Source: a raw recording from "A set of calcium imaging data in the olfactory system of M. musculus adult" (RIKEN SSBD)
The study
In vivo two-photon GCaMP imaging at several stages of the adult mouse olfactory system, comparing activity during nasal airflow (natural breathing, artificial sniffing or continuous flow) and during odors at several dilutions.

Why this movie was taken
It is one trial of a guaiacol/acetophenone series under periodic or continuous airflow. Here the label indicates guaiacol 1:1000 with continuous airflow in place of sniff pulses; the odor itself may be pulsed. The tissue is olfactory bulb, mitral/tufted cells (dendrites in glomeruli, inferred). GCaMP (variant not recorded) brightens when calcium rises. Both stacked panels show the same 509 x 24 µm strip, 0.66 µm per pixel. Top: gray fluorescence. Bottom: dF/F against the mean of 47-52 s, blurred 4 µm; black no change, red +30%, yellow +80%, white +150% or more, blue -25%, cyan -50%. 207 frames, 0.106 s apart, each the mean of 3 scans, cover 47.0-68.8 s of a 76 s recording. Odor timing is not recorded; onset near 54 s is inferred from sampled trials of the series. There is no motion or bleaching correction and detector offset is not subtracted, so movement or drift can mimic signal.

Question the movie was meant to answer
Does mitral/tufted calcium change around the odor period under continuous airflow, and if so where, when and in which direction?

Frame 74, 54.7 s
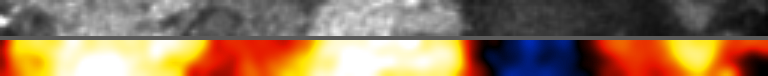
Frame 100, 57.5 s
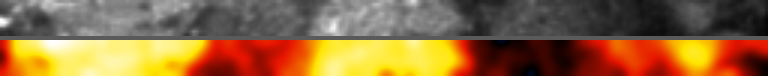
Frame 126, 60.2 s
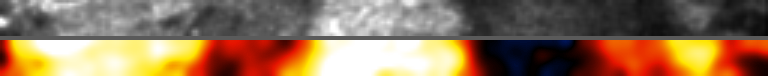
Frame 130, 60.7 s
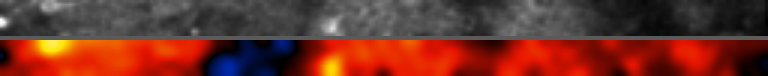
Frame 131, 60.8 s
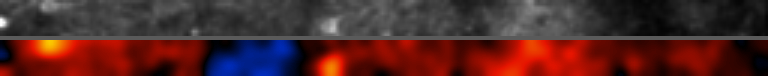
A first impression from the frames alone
A flanked glomerulus loses most of its odor response, goes below baseline while its neighbors are still active, and then recovers first. Seen: second-patch peaks fall from about 85% to 35-40% or less while the third holds near 150%. Parts of the patch are below the mean in late troughs. It reaches about 16% low at 61.5 s, then returns near its mean by 61.8 s while both neighbors remain 10-14% low. Inference: this combination fits inhibition directed at this glomerulus that builds during the train and lifts quickly. Sensory adaptation alone would explain the fading but not the below-baseline level and early release.

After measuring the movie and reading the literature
One glomerulus fades strongly; its undershoot is shared
In six of six trials one mouse olfactory bulb glomerulus lost far more of its response over ten odor pulses than its neighbors; afterwards it and both neighbors dipped below baseline, and under continuous airflow it was halfway back first, but nothing here shows that inhibition was the cause.

The deciding tests, sensory input to the faded glomerulus and GABA block, cannot be run on these movies. What follows is what is seen.

The strip shows five patches, taken to be glomeruli filled by mitral/tufted dendrites. Ten odor-locked calcium pulses at 1.67 Hz run from 54.6 to 60.4 s. G2, between G1 and G3, fades far more than they do: its last three peaks are 38% of the first, against 78 and 94%. G2 fades most in 6 of 6 movies, to 37-43% under continuous and 63% under periodic airflow. Bleed-through would understate this; saturation in the neighbors could hide an equal fade there.

Suppression during the train is not seen in raw signal: 1 of 54 G2 troughs averages below baseline, by 0.02, while the same measurement finds G4 clearly below. Correcting for indicator decay makes G2 troughs slightly negative, so a brief true dip is not excluded.

After the last pulse G2 crosses zero about 0.3 s before its neighbors in 117. All three fall to similar floors, near -0.14 to -0.15, from very different starting levels. Decay alone, from G2's own start and floor, predicts its crossing within 0.08 s in 6 of 6 movies, though this is partly circular. With a 0.2 s correction G2 silences within one frame of both neighbors in 5 of 6 movies, but not in 117, and with 0.15 s it leads by up to 0.3 s. The dip is shared; exact simultaneity is not established at 0.106 s sampling, each frame a mean of three scans.

Early release is the part that remains. G2 is half-recovered before both neighbors in 3 of 3 registered continuous-flow trials, by 0.64-0.96 s. By absolute level it exceeds both only in the two guaiacol trials. Trial 113 shows it too but moved 11 pixels. In periodic flow G2 does not lead in raw traces, 0 of 2; after correction it leads in one. G2 also stays a few percent low for seconds.

My reading that each glomerulus's own drive sets its pause is weak: G3 is driven more than G1 yet recovers before it. Inhibition targeted at G2 stays possible (about 25%) but is not favored, since fade and undershoot dissociate across airflow.

The nearest opened paper, PMC8474650, already reports glomerulus-specific M/T fading with stable input; PMC8059884 shows adapting input can match M/T calcium. The fade is a new case of a known kind. Only the recovery order is left, from one strip, and the likely source paper could not be read.

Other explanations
1. Inhibition directed at G2 that builds and lifts fast (first reader), about 25%. For: selective fade, negative corrected troughs, early half-recovery. Against: unfaded G1/G3 undershoot to a similar depth; fade and undershoot dissociate, as periodic flow gives less fade (0.63 vs 0.37-0.43) with a deeper G2 undershoot (-0.23 to -0.25 vs -0.13 to -0.18), though periodic baselines include sniff-driven activity.
2. Sensory adaptation plus a post-odor input pause. Losing tonic input can lower calcium below baseline, so the first reader's exclusion fails. In PMC8059884 suppressed M/T calcium nearly always came with suppressed glutamate. Untested here.
3. Equal input fade hidden by saturation of cells or indicator in G1/G3. Not excluded.
4. Bleed-through from G1/G3: late G2 signal rises from 0.06 to 0.14 toward G3. It would understate the fade and could lift G2's troughs.
5. Motion. Excluded in 117 (no more than 0.2 px); makes 113 unreliable.
6. A spontaneous G2 event at 61.8 s. Possible in one trial; similar early half-recovery in 118 and 114 argues against it.

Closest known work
Nearest: PMC8474650 (opened passages). M/T output falls over repeated odor while sensory input stays nearly stable (0.68 vs 0.96 in one preparation), varies by glomerulus, and some glomeruli become suppressed on later presentations. Same: glomerulus-specific output fade. Different: 3 s odors 6 s apart rather than 0.6 s pulses; passages read do not compare undershoot recovery times.
PMC8059884 (opened passages): adapting, suppressive and biphasic glutamate patterns across inhalations, highly correlated with M/T calcium, little evidence for lateral inhibition. Same: adaptation over inhalations. Different: passages read give no recovery order.
PMC7378796 (opened passages): cites GCaMP6f decay near 150 ms in cortex, shorter than the 0.2 s I used; indicator here unknown.
PMC11908152 (opened passages): suppression in M/T glomeruli across concentration.
PMC4585128 (abstract opening only): habituation attributed to reduced peripheral input.
Left as new: only the order of post-odor half-recovery among adjacent glomeruli, in three registered continuous-flow trials.

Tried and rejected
Pulse peaks from the color panel (clips; replaced). Motion or bleed-through as cause of the fade. In-train suppression in raw signal (1 of 54 troughs negative). A consistent G2 phase delay: about 0 in guaiacol and periodic trials, about +0.04 s relative to G1 in acetophenone continuous. Corrected from my first draft: simultaneous silencing within one frame in all six movies fails for 117 and depends on the decay constant; the airflow reversal fails in one of two trials after correction; 113 is dropped from registered counts. Scripts in checks failed and were rerun.

